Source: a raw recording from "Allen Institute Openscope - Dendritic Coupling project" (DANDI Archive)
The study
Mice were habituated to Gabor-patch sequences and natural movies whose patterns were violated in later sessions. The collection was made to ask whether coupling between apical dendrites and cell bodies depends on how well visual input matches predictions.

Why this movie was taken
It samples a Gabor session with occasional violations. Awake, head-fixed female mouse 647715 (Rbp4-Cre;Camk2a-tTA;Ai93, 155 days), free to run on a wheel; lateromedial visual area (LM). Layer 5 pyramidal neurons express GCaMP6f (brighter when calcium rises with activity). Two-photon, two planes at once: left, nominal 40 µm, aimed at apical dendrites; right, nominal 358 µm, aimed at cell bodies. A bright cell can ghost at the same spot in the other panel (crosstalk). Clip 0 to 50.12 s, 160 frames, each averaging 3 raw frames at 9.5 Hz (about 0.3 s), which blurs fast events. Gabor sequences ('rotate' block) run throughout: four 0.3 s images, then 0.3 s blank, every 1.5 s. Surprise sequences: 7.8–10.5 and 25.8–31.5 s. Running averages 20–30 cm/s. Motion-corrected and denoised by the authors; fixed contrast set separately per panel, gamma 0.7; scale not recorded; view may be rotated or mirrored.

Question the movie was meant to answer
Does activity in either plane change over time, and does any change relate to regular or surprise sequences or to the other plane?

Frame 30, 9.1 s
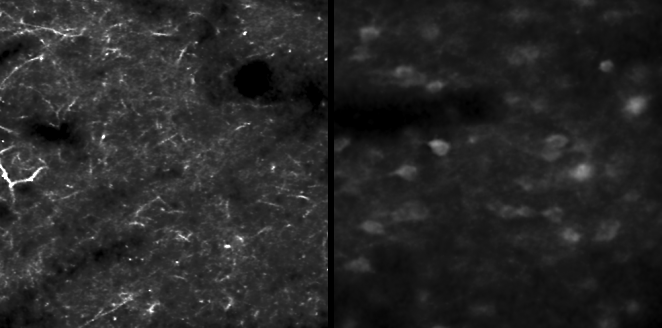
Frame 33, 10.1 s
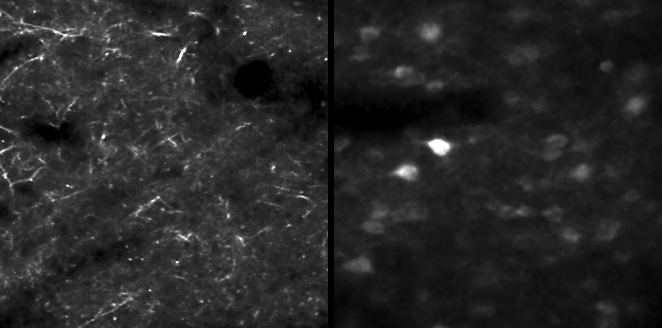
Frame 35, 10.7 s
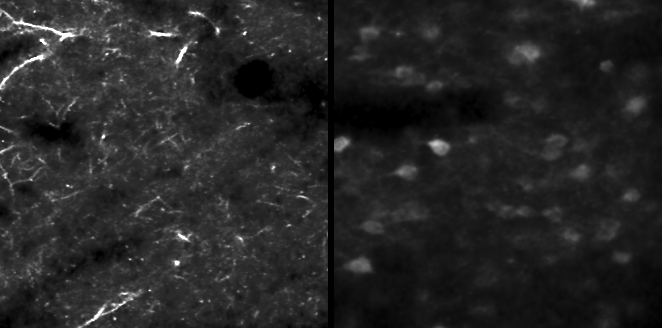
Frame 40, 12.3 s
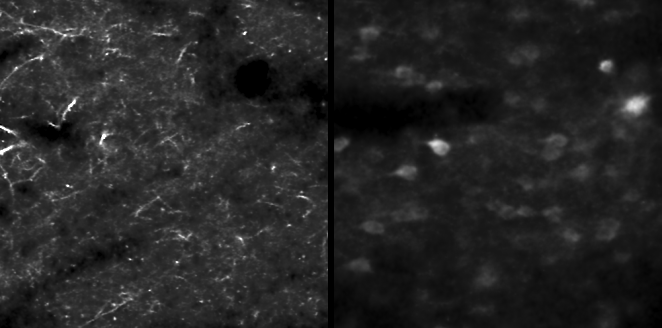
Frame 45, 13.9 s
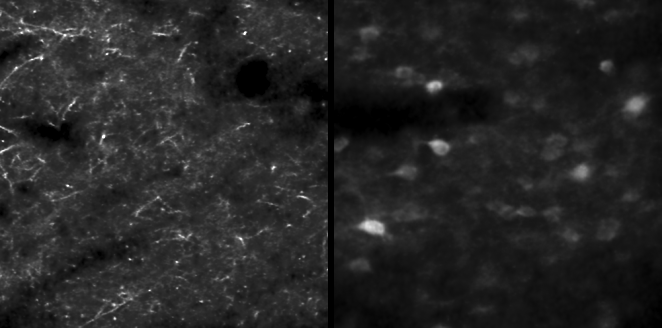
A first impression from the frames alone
How completely the fork fills seems to depend on time since its last event. The fork fills stem and both arms at 8.8-9.1 s, only partly at 12.9-13.2 s (about 4 s later), fully at 24.9-25.2 s (about 12 s later), mainly in one arm at 30.9-31.2 s (about 6 s later), and stem and arms again at 38.5-38.8 s (about 7.5 s later). At 34.0-34.4 s, about 3 s after the previous event, the mid-lateral soma flares strongly while the fork barely responds. Shorter gaps thus go with smaller tuft invasion. From established work, slow sodium-channel inactivation or lasting dendritic inhibition can make backpropagation history-dependent. If real, coupling would vary over seconds with recent dendritic activity, a confound for any surprise effect. A rival reading is that the 34.0 s bout had a different source, since several somata fired together then and perisomatic drive could spare the tuft.

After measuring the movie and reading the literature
Tuft filling varies; recovery-time link unproven
In one probable mouse nerve cell, two of six strong cell-body bursts came with almost no calcium in most of a branch near the brain surface, but these six bursts cannot show that the wait since the last event sets this, and five other movies gave no support.

The test the claim needs, fork filling against gap over the whole session with soma size and population activity controlled, cannot be run on a 50 s excerpt. The tests that could be run do not support it beyond this cell.

A Y-shaped dendrite at the left edge of the tuft plane rises in the same six bouts as one deep soma, although at 34.0 s only faintly. With up to two frames of lag their correlation is 0.68, against at most 0.55 for time-shifted controls over 35 somata. At zero lag the margin is thin (0.54 against 0.53), and the right arm alone does not exceed chance. They are probably one layer 5 neuron; no trunk is traced.

Filling varies. At 9.1 and 25.2 s the whole visible fork is bright, to display clipping. It fills moderately at 38.8 s and weakly in the right arm at 13.2 s. At 31.5 s signal is nearly confined to one spot on the left arm, and at 34.0 s there is almost nothing. So the right arm nearly failed in 2 of 6 bouts. Soma rise does not predict this: 322 units came with 3 in the proximal right arm, 197 with 85.

The proposed rule is weaker. The first reader skipped the 34 s event, so the last gap is 4.7 s, not 7.5 s, and that event fills better than the one after 6.3 s. Five gaps trend upward (rho 0.70, p 0.12 in the right arm; 0.90, p 0.04 in the spot), but the pattern was picked after viewing, and without the 34 s event the right-arm trend is 0.40. The two bouts with most coactive somata also follow the shortest gaps, so the clip cannot separate these readings.

In 18 other pairs from six movies there was no positive gap effect (p 0.59 and 0.92). Comparisons matched for soma size split 17 for and 20 against. One pair in this clip agrees through a single 1.6 s gap; one pair in the same mouse's other LM movie disagrees.

Averaging three frames, authors' denoising and contrast clipping could distort onset order and the largest peaks. They are unlikely to create the contrast between full and near-absent filling, which is about 10-fold or more in the right arm, though denoising could suppress weak signal and raw data were not available. The excerpt, with only six events, could easily produce a chance trend.

Partial coupling is known: about 40% of layer 5 somatic events in V1 fade before the tuft, mostly small ones (PMC6974354). What is left is one cell with weak filling at substantial soma rises. Mechanism, including sodium-channel inactivation and inhibition, is untested.

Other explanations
1. Time since last event controls filling (slow sodium-channel inactivation or lasting inhibition), about 12%.
For: rho 0.70-0.90 over 5 gaps; soma-matched comparisons within this cell 6 agree, 2 disagree (not independent). In the same clip soma (31,265) gave tuft 0.95 after 12.0 s and 0.20 after 1.6 s at similar soma size (0.98, 0.89).
Against: non-monotone; weak without 34.0 s; no effect in 18 other pairs; 17 against 20 in matched comparisons; same-mouse soma (297,95) gave tuft 0.09 after 4.4 s and 0.90 after 3.2 s, with soma 0.74 and 0.98.

2. Population bouts have a different source that spares the tuft. Not separable from rival 1.
For: five other somata above half-maximum at 13.2 and 34.0 s, 0-2 otherwise; rho about -0.6, not significant at n 6.
Against: the 31 s event had one coactive soma and still failed to fill the right arm.

3. Fork and soma are different correlated cells, about 15%.
For: no trunk traced; amplitudes unrelated; right arm alone not above chance.
Against: 6 of 6 bouts, 0.68 against 0.55.

4. Drift, crosstalk or clipping as full account, under 5%.
Against: stable image; separate positions; the weak events are mostly unclipped.

5. Running or surprise, unsupported. Running rho 0.12-0.32. One of the two full fills was in a surprise block (9.1 s), the other began just before one, and the 31 s spot came at a block's end. Sequence phase Rayleigh p about 0.36.

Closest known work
PMC6974354, opened by passages, nearest: soma, trunk and tuft GCaMP in layer 5 of mouse V1. Same: about 40% of somatic events attenuate towards the tuft, almost all tuft events appear at the soma, 3% are branch-specific. Differs: there small events attenuate most; here 2 of 6 events with mid-to-large soma rises nearly failed. The passages read do not test time since last event. Left as new: a single-cell example in LM of weak tuft filling at substantial soma rises, plus an untested interval idea.
PMC10860604, opened by passages: similar stimulus, but compartments from different neurons; discusses context-dependent coupling.
PMC10192216, not opened: data descriptor.
PMC5456112, not opened: variable backpropagation in thalamic neurons.
Searches on dendritic sodium inactivation returned no direct in vivo test at seconds scale; the slice effect is recalled, not read.

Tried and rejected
Drift: shift at most 0.1 px. Soma amplitude: rho about zero or negative. Running: rho 0.12-0.32. Gabor phase: Rayleigh p about 0.36. Interval effect on event size generally: tuft ROIs mean rho 0.06 (n 21, p 0.48), somata 0.01 (n 99, p 0.92). Soma-matched comparisons: 17 agree, 20 disagree; one 14-event pair, with only its rho printed (0.13 tuft, -0.32 ratio), was left out. The automated pairing recovers the finding's own pair and pattern, but most other pairs have few events and variable soma size, so the negative is weak. A check was a truncated first run of a check. Not run: full session, and gap with population activity as joint predictors (6 events are too few).

